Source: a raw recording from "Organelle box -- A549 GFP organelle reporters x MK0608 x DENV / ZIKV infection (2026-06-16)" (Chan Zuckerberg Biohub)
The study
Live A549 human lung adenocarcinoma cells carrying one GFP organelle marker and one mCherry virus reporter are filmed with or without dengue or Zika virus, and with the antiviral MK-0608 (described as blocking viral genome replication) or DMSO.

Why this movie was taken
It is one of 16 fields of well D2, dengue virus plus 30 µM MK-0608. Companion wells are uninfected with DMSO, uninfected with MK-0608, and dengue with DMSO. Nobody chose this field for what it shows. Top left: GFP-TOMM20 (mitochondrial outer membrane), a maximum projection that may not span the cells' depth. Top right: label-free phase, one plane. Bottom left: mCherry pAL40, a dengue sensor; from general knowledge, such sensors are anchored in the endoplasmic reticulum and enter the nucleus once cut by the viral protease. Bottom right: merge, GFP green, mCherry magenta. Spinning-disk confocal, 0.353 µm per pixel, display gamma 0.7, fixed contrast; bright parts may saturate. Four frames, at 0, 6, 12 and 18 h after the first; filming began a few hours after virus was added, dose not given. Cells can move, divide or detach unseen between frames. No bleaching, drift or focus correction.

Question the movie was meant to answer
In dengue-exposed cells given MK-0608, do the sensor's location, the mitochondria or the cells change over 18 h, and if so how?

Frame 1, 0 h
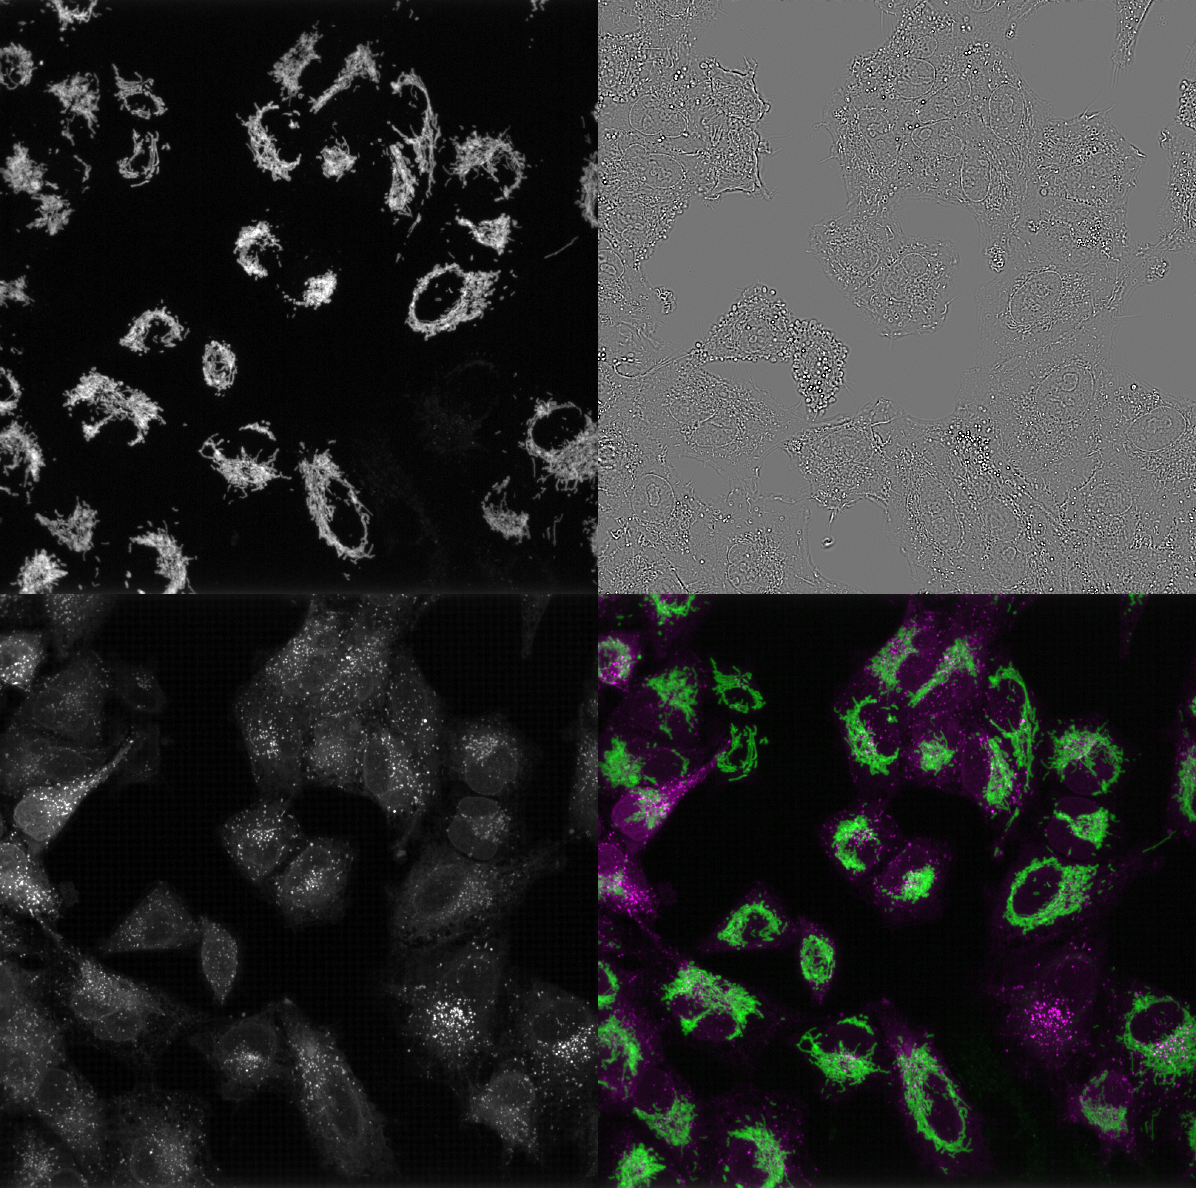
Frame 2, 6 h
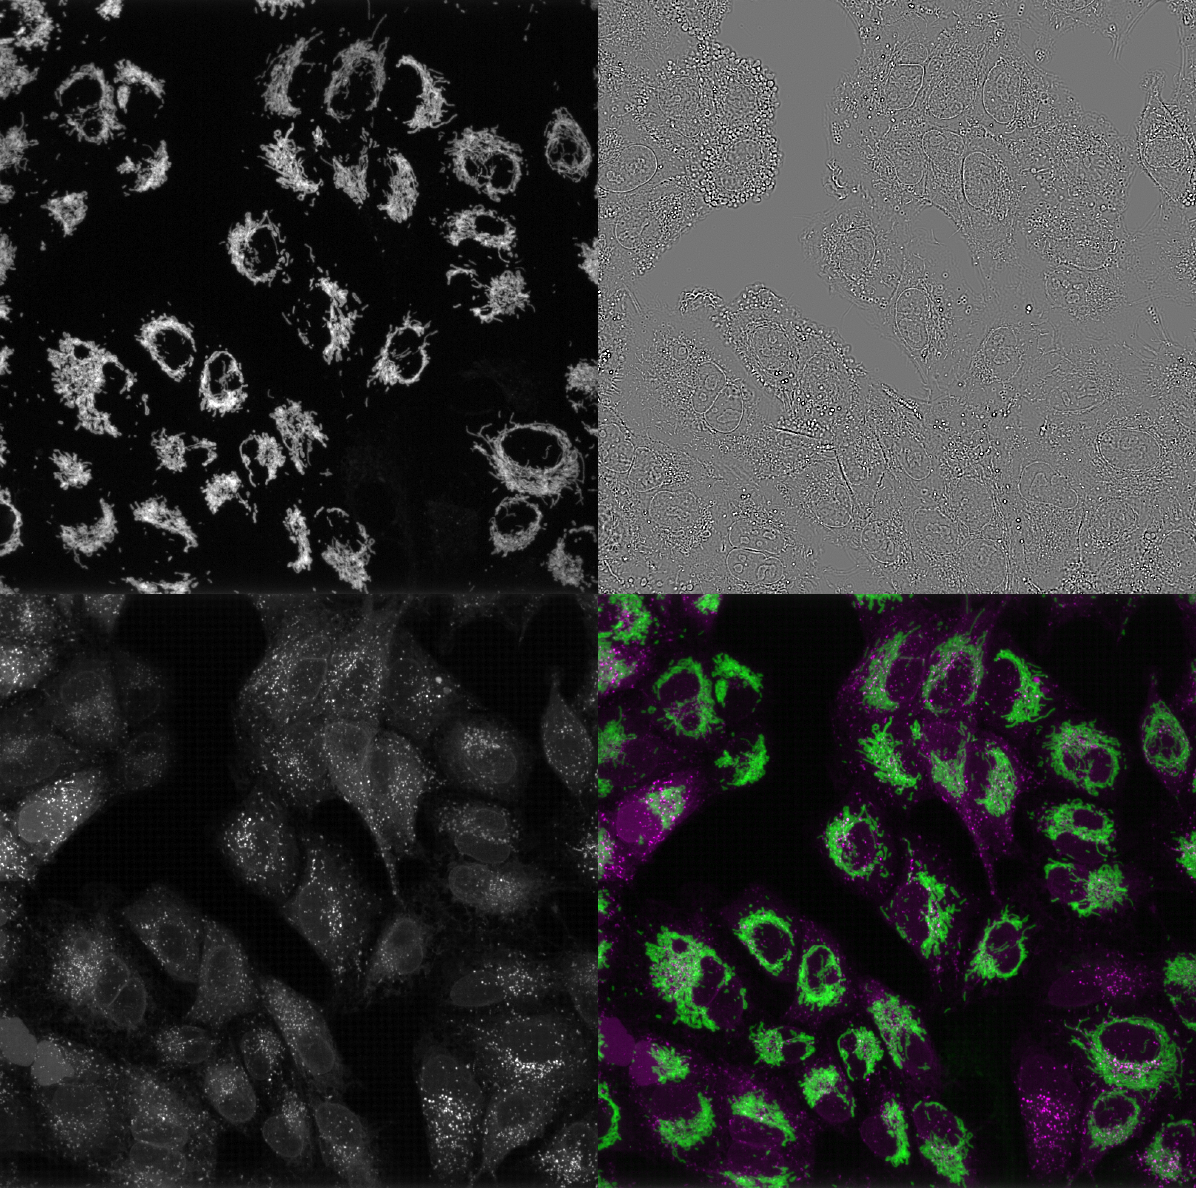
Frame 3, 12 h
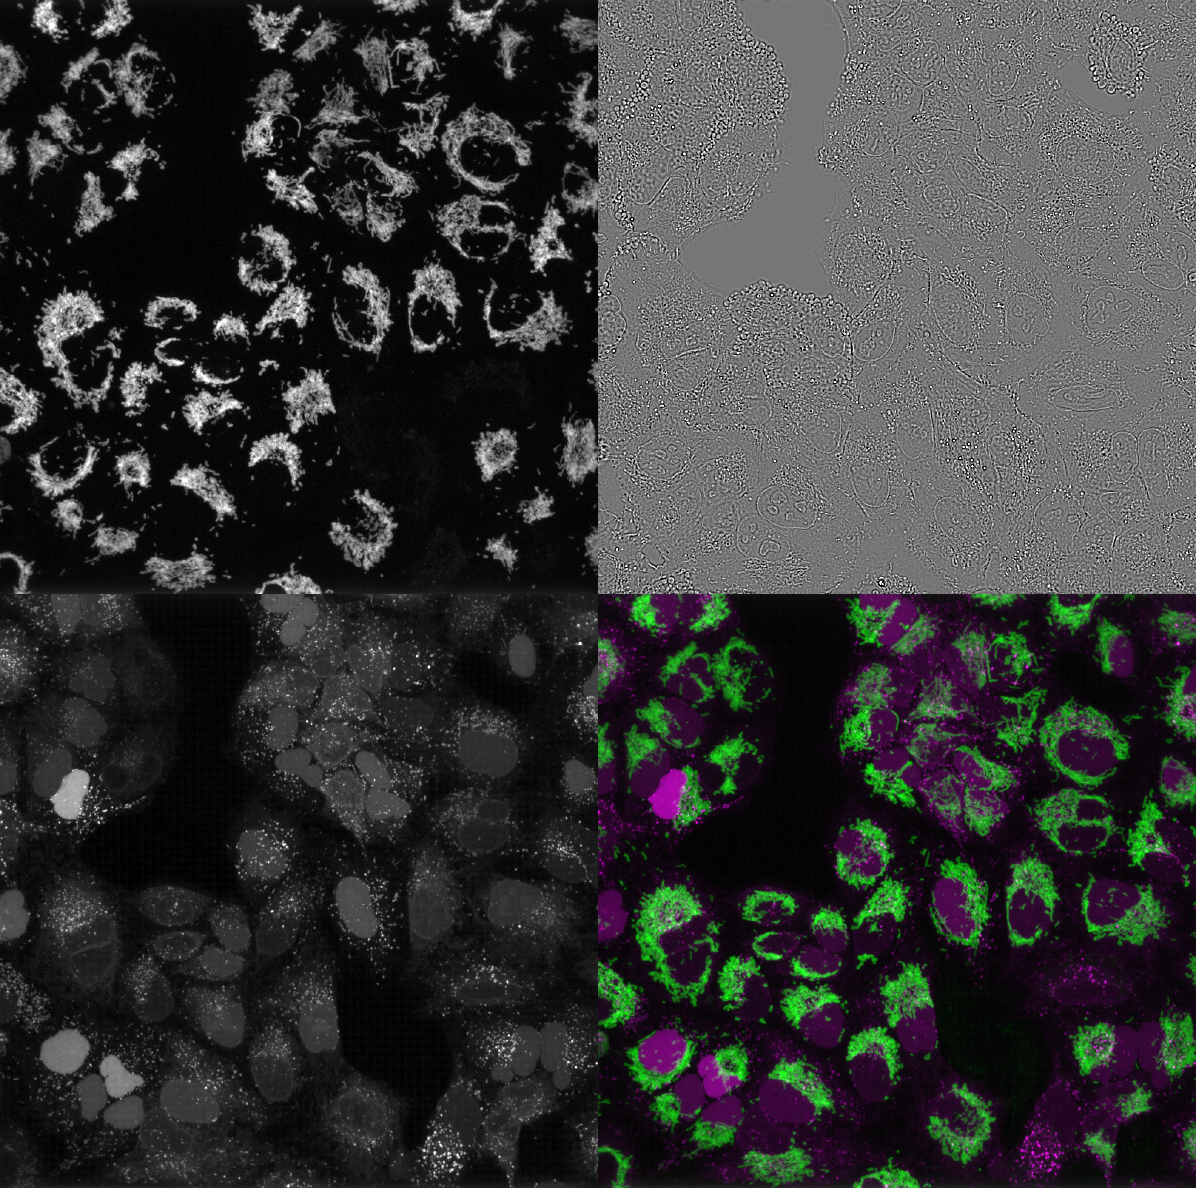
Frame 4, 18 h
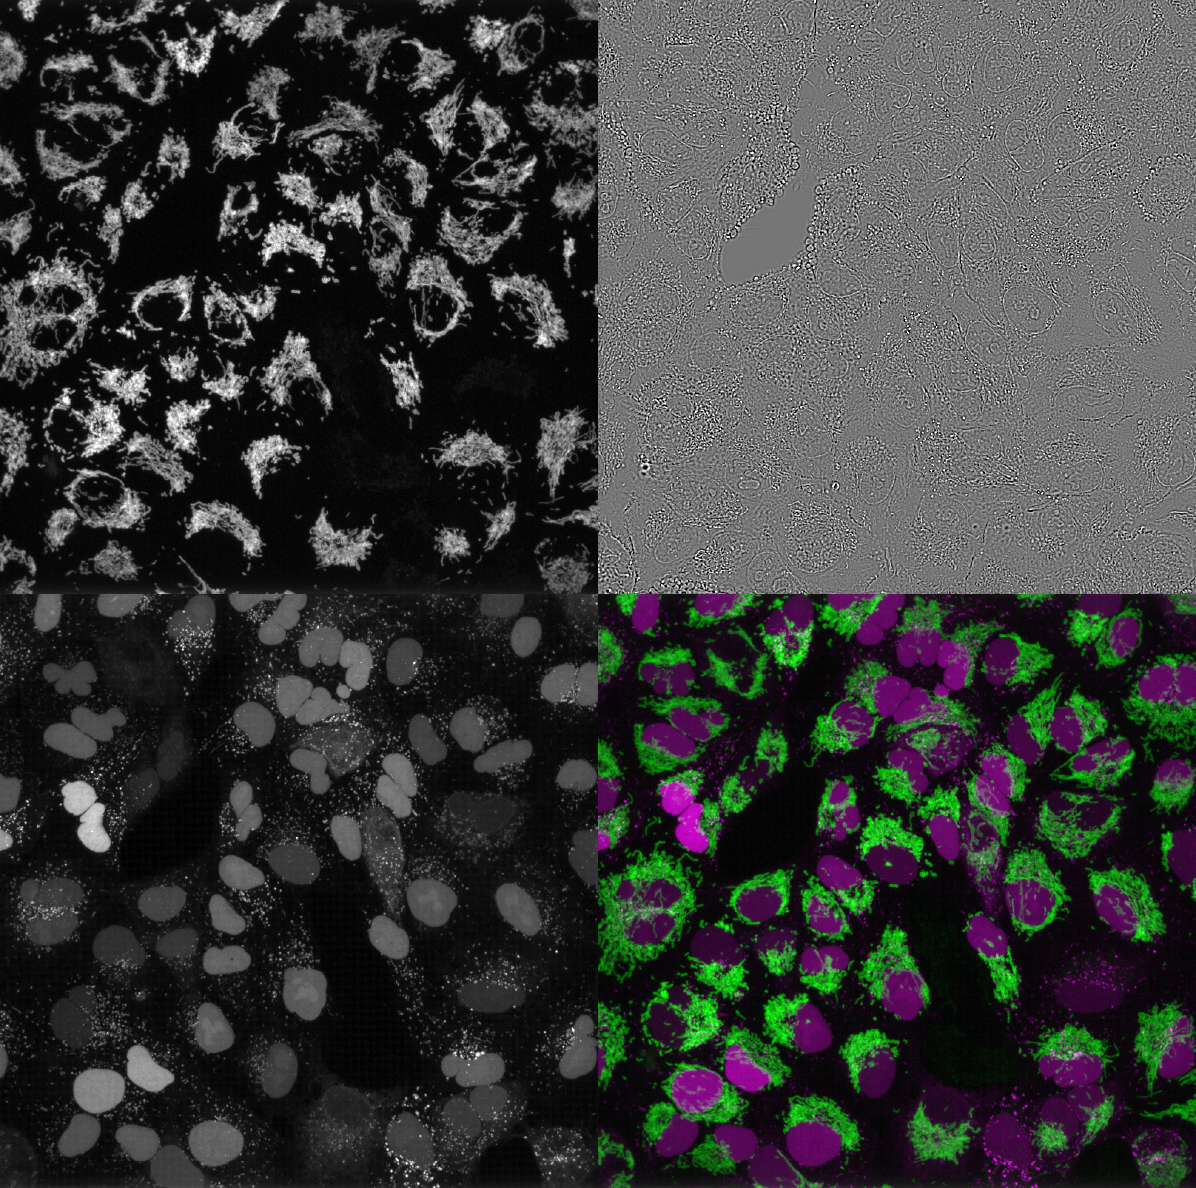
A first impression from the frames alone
Dengue sensor relocates in nearly all cells despite 30 µM MK-0608, possibly with a delay. Frames: nuclei at least 1.5 times their cytoplasm went from 0 of 23 scored at 0 h to 3 of 35, 26 of 52 and 58 of 65 at 6, 12 and 18 h, while diffuse cytoplasmic signal fell. At 6 h, two dengue fields with DMSO had 27 of 62, and uninfected fields had none of 54 at 18 h. Knowledge: blocking genome copying does not directly stop translation of incoming RNA or an already made protease. Inference: the drug slows but does not prevent protease build-up, so the sensor reads translation plus any residual replication. A binary endpoint at 18 h could miss a real antiviral effect.

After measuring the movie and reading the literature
Dengue sensor moves later in the antiviral-treated well
In one well of dengue-exposed lung cells given the antiviral MK-0608, the virus sensor had moved into 63 of 69 scored nuclei of one field by 18 hours, and in three of three fields it moved about six hours later than in two fields of the one untreated infected well; whether the drug caused the delay is untested.

The drug's role cannot be settled here: there is one well per condition and no viral RNA, NS3, drug titration or inactivated virus. What follows separates what is seen from what is inferred.

Dengue makes a protease that cuts its own polyprotein. The sensor in these A549 cells is presumed (general knowledge) to sit on the endoplasmic reticulum until that protease frees it to enter the nucleus. MK-0608 is described as blocking genome copying; does it keep the sensor out?

Seen: not by 18 h. In the main field the sensor is reticular and punctate at 0 and 6 h and nuclear at 18 h. Nuclei at least 1.5 times their cytoplasm went from 1/26 to 2/37, 28/58 and 63/69, close to the first reader's counts.

Seen: it is late. At 6 h, 6/102 nuclei in three drug fields passed, against 32/76 in two dengue fields with DMSO (24/45 and 8/31); an uninfected field gave 3/36, so the drug fields match background. Diffuse sensor over mitochondria, which needs no nuclear scoring, hardly separates the arms at 6 h but does at 12 h: 0.73-0.78 of the start in 3 of 3 drug fields, 0.38-0.40 in 2 of 2 DMSO fields. Interpolated half loss is 16.2-17.1 h against 10.6-10.8 h. At 18 h the drug fields still hold more (0.38-0.46 against 0.22-0.29). Two uninfected fields end where they began. One drug field was identified only by its folder number. Bleaching, saturation and projection, alike in all arms, do not explain the shift.

Inferred: partial inhibition. A Zika study quotes effective concentrations of 5-15 µM for this compound against dengue and other flaviviruses and calls it relatively weak, yet also found 11 µM almost abolished Zika antigen, which counts against. Loss of diffuse sensor accelerates from 6 to 18 h, arguing against a fixed early protease pool but not separating residual replication from continued translation of incoming genomes. A smaller or later inoculum in the drug well would give the same shift, and agreement among fields of one well cannot exclude it.

Closest in print is FlavER, whose dengue relocation starts about 8 h after infection; a SARS-CoV-2 protease reporter has been used at 16 h for polymerase inhibitors. I found no report of this timing with MK-0608 in ten searches of open papers. It is a useful caution that a yes-or-no count at 18 h could hide a difference visible earlier, but it is mechanistically expected.

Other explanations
1. Well-to-well difference in virus dose or time of addition, drug irrelevant: 0.25. For: one well per arm; a pure time shift is its expected form; dose not recorded. Against: 3 of 3 drug fields (16.2-17.1 h) are separate from 2 of 2 DMSO fields (10.6-10.8 h), but fields of one well share one inoculum, so this does not exclude it.
2. Replication blocked, sensor cut by protease translated from incoming genomes: 0.12. For: 63/69 nuclei convert, and continuing translation could give an accelerating curve. Against: little change by 6 h, then a steep fall; needs enough protease from input RNA alone.
3. Drug alone slows sensor cutting, nuclear import or metabolism, or moves the sensor: about 0.03. Uninfected + drug stays flat, against movement by drug alone in that field; slower import was not tested.
4. Imaging artefact (bleaching, drift, gamma, projection, saturation): <0.01, by the uninfected and brightness checks.
5. Crowding: C2_9 is fuller and C2_12 sparse, yet half times are 10.8 and 10.6 h. Unlikely, though at 6 h their nuclear fractions differ (24/45 and 8/31).

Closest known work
Nearest: PMC9640912 (opened by keyword passages), FlavER, an ER-anchored, protease-released nuclear reporter. Same: live dengue infection, relocation beginning about 8 h after infection and rising; time of half-maximal nuclear signal determined per cell (n = 23). Differs: no polymerase inhibitor in the passages returned. What is left as new is only the timing of such a sensor with MK-0608 present, in one well.

PMC4862633 (opened by passages): 7DMA, understood from general knowledge to be MK-0608. Same: polymerase inhibitor, moderate flavivirus potency (5-15 µM quoted), acts at onset of RNA replication, delays disease in mice. Differs: Zika, no live sensor; 11 µM nearly abolished viral antigen.

PMC9558224 (opened by passages): SARS-CoV-2 protease-to-nucleus reporter with remdesivir and molnupiravir dose curves at 16 h. Same: polymerase inhibitors read through a protease sensor. Differs: virus, single endpoint.

PMC12336820 (opened by passages): cleavage kinetics of related flavivirus sensors by live imaging; no polymerase inhibitor in the passages returned.

PMC12057363 (opened by passages): a 7-fluoro relative, dengue EC50 0.5-1.0 µM. PMC11271582 (opened): no match for the compound.

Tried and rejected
Two automatic detectors of bright nuclei marked puncta clusters and small bright cells as nuclei, with 6-20 hits per uninfected frame, so their counts were not used as fractions. A field-overlap test by cross-correlation gave a value above 1 and was discarded; overlap between fields of a well is untested. view_frames would not show 'other2'; its frames were read by script.

Measurements against or weakening the reading: 3/36 false positives in uninfected B2_3; 8/31 against 24/45 between the two DMSO fields; almost no separation of D2_3 from DMSO by diffuse signal at 6 h; a 10% dip in uninfected A2_4; a lower starting signal in D2_5 (49 against 71-87 elsewhere); drug fields not fully caught up at 18 h.

Limits: two large rounded cells in C2_12 and some edge or unclear nuclei were not seeded; nuclei were not counted at 12 and 18 h outside the main field; the TOMM20 mask includes some signal over nuclei, so late diffuse signal may be overestimated. Mitochondrial shape was not measured.

